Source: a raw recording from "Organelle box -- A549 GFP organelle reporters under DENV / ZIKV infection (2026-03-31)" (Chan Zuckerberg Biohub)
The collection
Live A549 human lung adenocarcinoma cells, each well carrying one GFP-tagged organelle marker, were imaged in 3D every 6 hours on a spinning-disk confocal, uninfected or infected with Dengue or Zika virus, to follow organelles over time. With this marker there are 17 uninfected fields (wells A6, B6), 9 Dengue (C6) and 9 Zika (D6).

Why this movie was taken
It is one uninfected control field, well A6; no virus was added. Left panel: GFP-tagged RAB11A, a marker for recycling endosomes, shown as the archive's maximum projection, which may not span the cells' whole depth; reduced in size, gamma 0.7, fixed contrast, so the brightest parts can saturate. Right panel: label-free phase of the same field, one plane, reconstructed from brightfield. Virtual-stain nucleus and membrane channels are not shown. Four frames, at 0, 6, 12 and 18 h after the first frame; 0.352 µm per pixel. Cells can move, divide or detach unseen between frames. No correction for bleaching, drift or focus was added. The field was not chosen for what it shows.

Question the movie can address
In uninfected cells, what do the RAB11A signal and the cells' number, shape and position look like at each time point, and do they change over 18 h?

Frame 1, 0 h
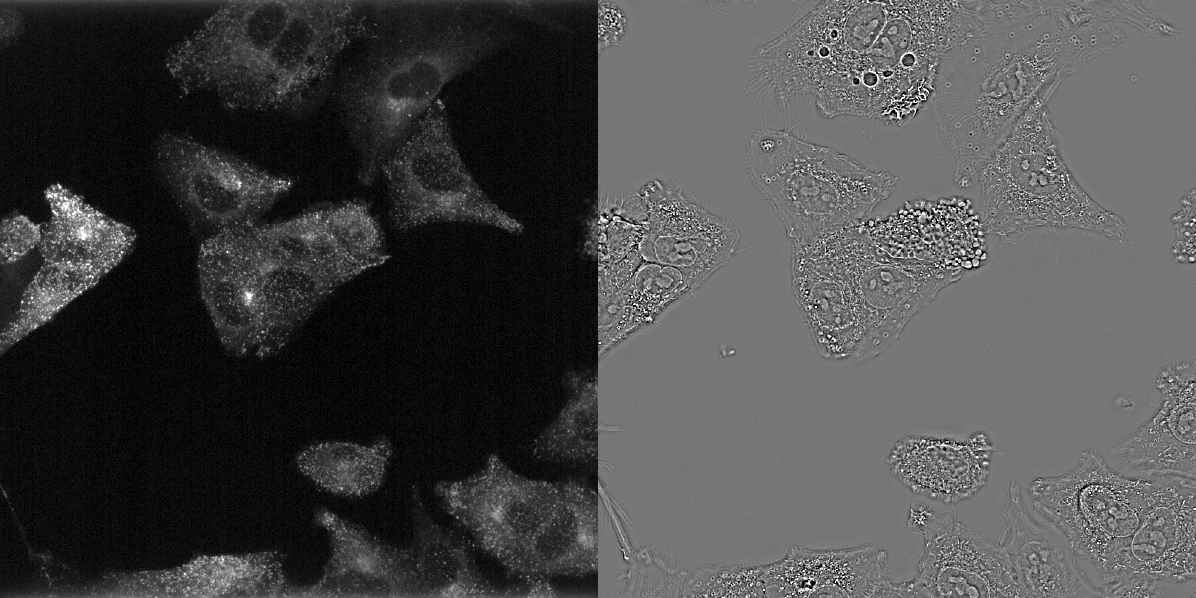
These A549 lung carcinoma cells keep returning internalised membrane and receptors to their surface, and GFP-RAB11A marks the recycling endosomes on that route. In other cells, cargo such as transferrin receptor passes from sorting endosomes to RAB11A-positive carriers, often clustered around the mother centriole (PMC8933627); microtubule motors move these carriers, and myosin Vb either carries them along actin (PMC6328864) or tethers them in the actin-rich periphery (PMC2533098). No virus was added here, so this field gives the baseline for judging whether Dengue or Zika rearranges the compartment.

At 0 h the recycling system looks organised in both its usual pools. Fine RAB11A puncta fill the cytoplasm, and several cells gather a brighter cluster beside the nucleus, probably the pericentriolar compartment. Puncta also collect at pointed cell corners, which would suit membrane delivery to protrusions, although a still frame cannot show transport. Nuclei exclude most of the signal; the diffuse haze may be cytosolic RAB11A or unresolved vesicles. The cells at the left edge are at least twice as bright as the central group, probably from higher expression, though thickness also adds signal in a projection.

The culture is sparse, covering roughly 40% of the field, with most cells flat and spread, singly or in small groups. Two compact, granular cells, one isolated and one blebbing against the central group, may be stressed, dying, poorly attached or just out of division; similar cells are cut off by the field's edges. One upper cell carries large round vacuoles or droplets in phase and two closely apposed nuclei, probably in a single binucleate cell, so even uninfected cells vary.

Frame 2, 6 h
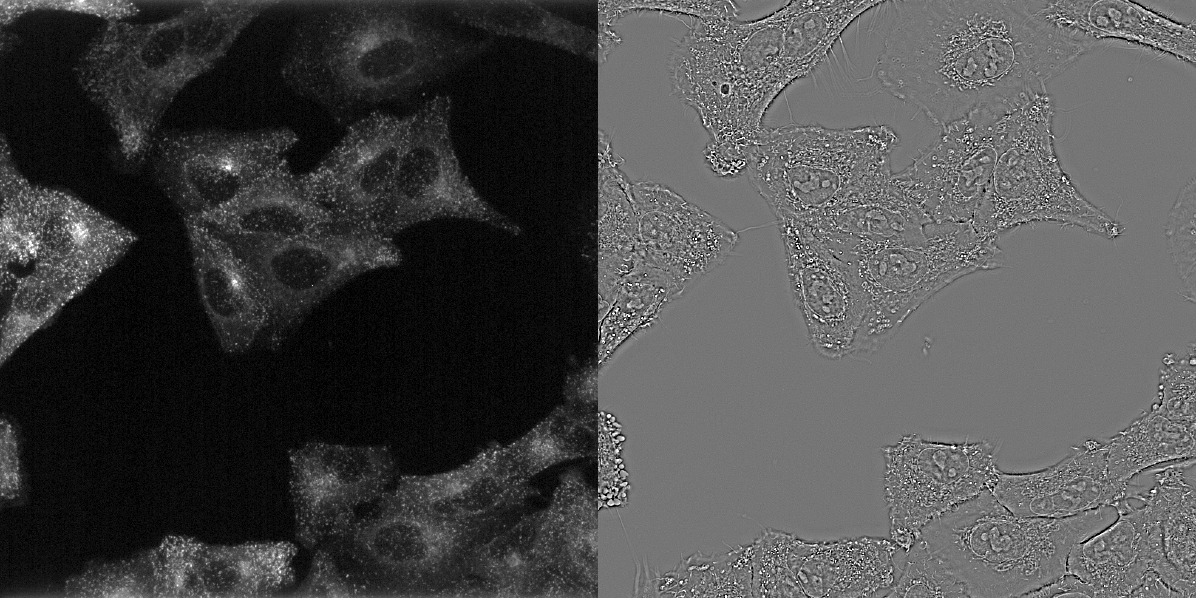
The cells have spread and closed ranks while keeping their recycling system in the same two pools. RAB11A puncta still fill the cytoplasm, and the bright juxtanuclear cluster persists in the left-edge cell and in the upper and lower-left cells of the central group. It has brightened in the upper cell and has a punctate streak along the nucleus in the lower-left one. Such persistence fits a centrosome-anchored compartment whose vesicles turn over, though 6 h sampling cannot show traffic.

Flat cells now occupy the sites of both compact, granular cells, so my suggestion that these were dying looks less likely. They probably reattached or respread after division, although replacement by neighbours is possible. Another compact, blebbing cell has appeared at the left edge.

The right-hand cell of the central group had one nucleus; two now lie side by side there, from an unseen division or a neighbour moving in, perhaps from the adjacent granular site. The upper vacuolated cell, recognisable by its paired nuclei, has elongated, lost most of its vacuoles and gathered RAB11A in a tapered, granular end, possibly supplying or retrieving membrane as it migrates. Keeping both nuclei in one narrow body supports its being binucleate. Cells along the lower edge now form a more continuous sheet.

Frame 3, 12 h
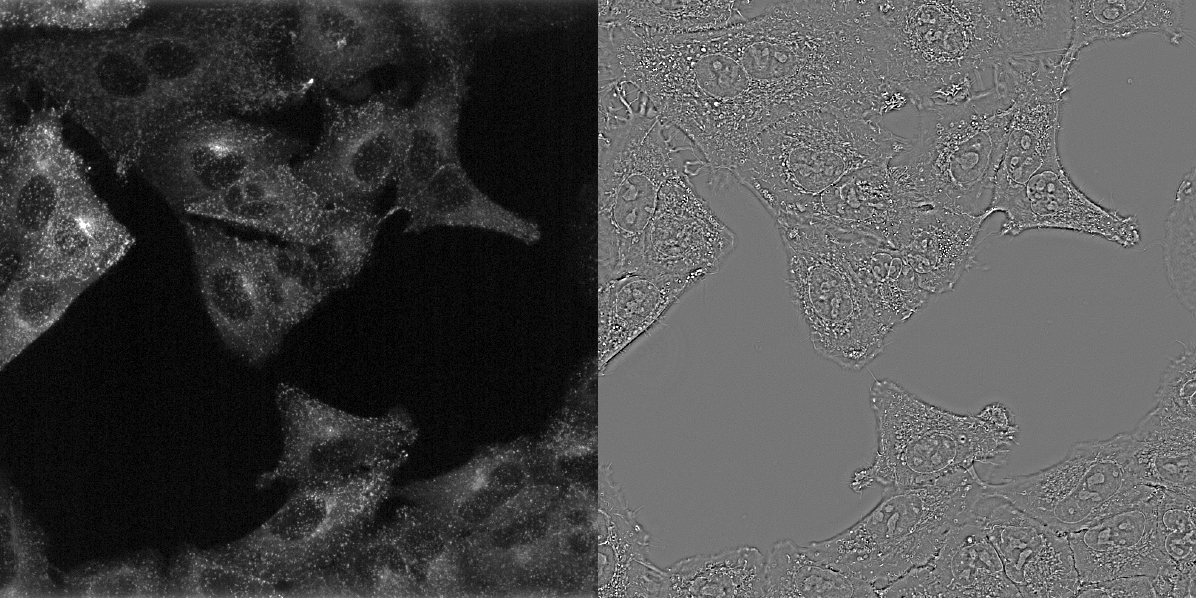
The cells keep migrating and joining up while their recycling compartment holds its layout. The upper cell that tapered at 6 h has spread into a broad, flat sheet bridging toward the central group. Its RAB11A is now mostly dispersed: a small tuft remains at the old tip, and a new bright patch sits at a granular corner on the opposite side, so peripheral gathering follows the cell's changing corners. Its two nuclei, present since 0 h with no border between them, suggest one binucleate cell. Its signal is only slightly lower than before, and cells across the field show no overall fading, so thinning is likelier than bleaching. A lower cell has pushed into open substrate, with protruding, ruffled corners.

RAB11A still clusters beside the nucleus in the upper central cell and the left-edge cell, where it is drawn into a short streak; the lower-left cell's cluster is dimmer and looser. Puncta line the middle cell's straight edge along a gap in the signal, possibly carriers held at cortical actin, and strands of puncta divide the signal-poor area over its nucleus, either lobes or overlying endosomes.

The main nuclear change is in the lower-middle cell. At 6 h its site held one oval nucleus about 21 by 16 µm; now at least four small, smooth-bounded bodies with nucleolus-like inclusions cluster there, excluding RAB11A. They are probably lobes or micronuclei, perhaps after an aberrant mitosis, although another cell could have moved in. The right-hand pair appears to have become three nuclei, by unseen division or arrival.

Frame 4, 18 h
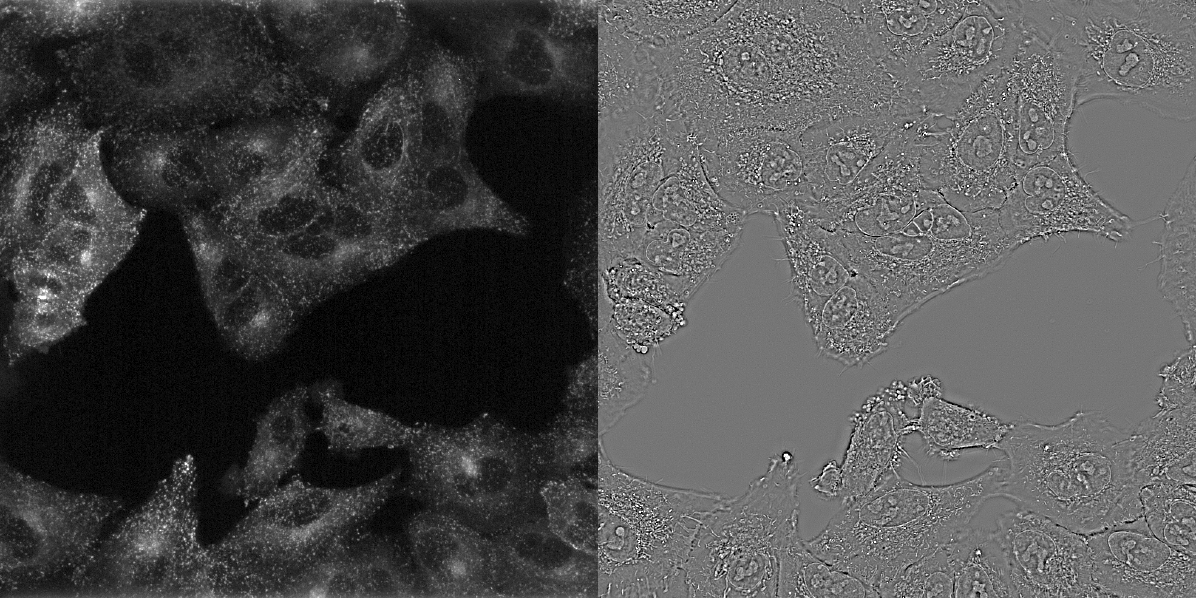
The uninfected cells are still spreading and probably dividing, with RAB11A kept in both pools. In the central group, the upper cell and the lower-left tip cell each held one large nucleus of about 240 µm² at 12 h. Each site now holds two smaller nuclei, about 140 to 190 µm², and each nucleus has its own RAB11A cluster. Paired smaller nuclei with a cluster apiece most simply mean two unseen divisions, each daughter rebuilding a recycling compartment.

The ruffled lower cell has been replaced by two smaller ones that meet near a blebby corner and are joined by a thin strand carrying some RAB11A; a nucleus is clear in only one, but daughters of an unseen division remain likely. At the left edge, where a flat cell lay, two compact, blebbing cells hold bright RAB11A foci facing each other across a thin dark line. That suggests a recent division. In other cells, RAB11 endosomes enter the furrow and midbody (PMC3310825), and centrosomes carrying them can move toward the bridge before abscission (PMC8933627), which would place two clusters face to face; they could also be two recycling compartments beside a shared border.

A lower-edge cell has extended a tapered protrusion packed with puncta, probably supplying or retrieving membrane there. The middle cell's lined edge has gone as neighbours closed the gap. Where it met the cell with fragmented nuclei, three large and two small nuclei now abut, all excluding RAB11A and containing nucleolus-like bodies. These are nuclei rather than vacuoles, but whether one cell or several own them is unclear.

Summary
Recycling endosomes return internalised membrane and receptors to the cell surface. In other cells, RAB11A-positive carriers gather near the centrosome and travel along microtubules and actin. Here, uninfected A549 cells kept both scattered puncta and juxtanuclear clusters throughout 18 h, while the culture around them reorganised.

At 0 h the cells were sparse, mostly flat, and included two compact, granular cells. By 6 h flat cells occupied those sites, and neighbours had closed ranks. At 12 h an upper, probably binucleate cell that had been tapered, with RAB11A gathered at its tip, had become a broad sheet with mostly dispersed puncta, and one central cell's single nucleus had given way to a cluster of small ones. By 18 h the upper cells and central group were nearly continuous. Two central cells had each been replaced by a pair with smaller nuclei and a RAB11A cluster apiece, two smaller cells had replaced one lower cell, and a compact pair at the left edge held facing RAB11A foci. All these pairs fit recent divisions, though none was seen. The layout is therefore stable, but individual clusters brighten, loosen or move as cells change shape.

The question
Partly answered. All four frames show RAB11A as puncta with a juxtanuclear cluster in some cells and most signal excluded from nuclei, with no consistent rearrangement. Typical signal within cells stays level, so there is no sign of field-wide bleaching. Brightness differs between cells: those at the left edge remain among the brightest, although that area's mean falls by about a quarter, while the upper cell is dim from the start. Cell number rises: the central group goes from five or six nuclei at 0 h to about ten large and two small ones at 18 h. Division and arrival cannot be separated everywhere, but paired smaller nuclei favour division at two sites. Cells flatten, move and fill gaps steadily, cover rising from roughly 40% to 70% of the field in near-equal steps. Three other uninfected fields, one from the same well and two from another, also fill in at level RAB11A brightness. Six-hour sampling prevents reliable tracking, and these few fields cannot establish the normal range.

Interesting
1. The central group's right-hand and lower corners stay within about 12 µm in all frames while the cells behind them change, and the free edge between them is smooth and concave by 18 h. Durable adhesions may carry a contractile actin arc. Moderately sure of the pattern, unsure of the cause. Test with paxillin and actin imaging, plus myosin inhibition.

2. A single nucleus of about 21 by 16 µm in the lower-middle central cell at 6 h gives way to at least four small nuclear bodies at 12 h, and three large and two small nuclei abut nearby at 18 h. This could be mitotic slippage, chromosome missegregation, failed cytokinesis or overlapping cells; in other cells, slippage produces deformed, unstable nuclei (PMC13672370). Moderately sure of the nuclei, unsure of the cause. Test with the nucleus and membrane channels, and minute-scale histone imaging.

3. Compact, granular cells at 0 h give way to flat cells by 6 h, and a compact, blebbing pair appears at 18 h. In another uninfected well, a pair still joined at a narrow neck is blebbing in the same way, with RAB11A concentrated at the neck. Compaction may therefore be a reversible state around division rather than death; the 0 h cells might equally have been reattaching. Low to moderate confidence. Test with cell-cycle and viability reporters every few minutes.

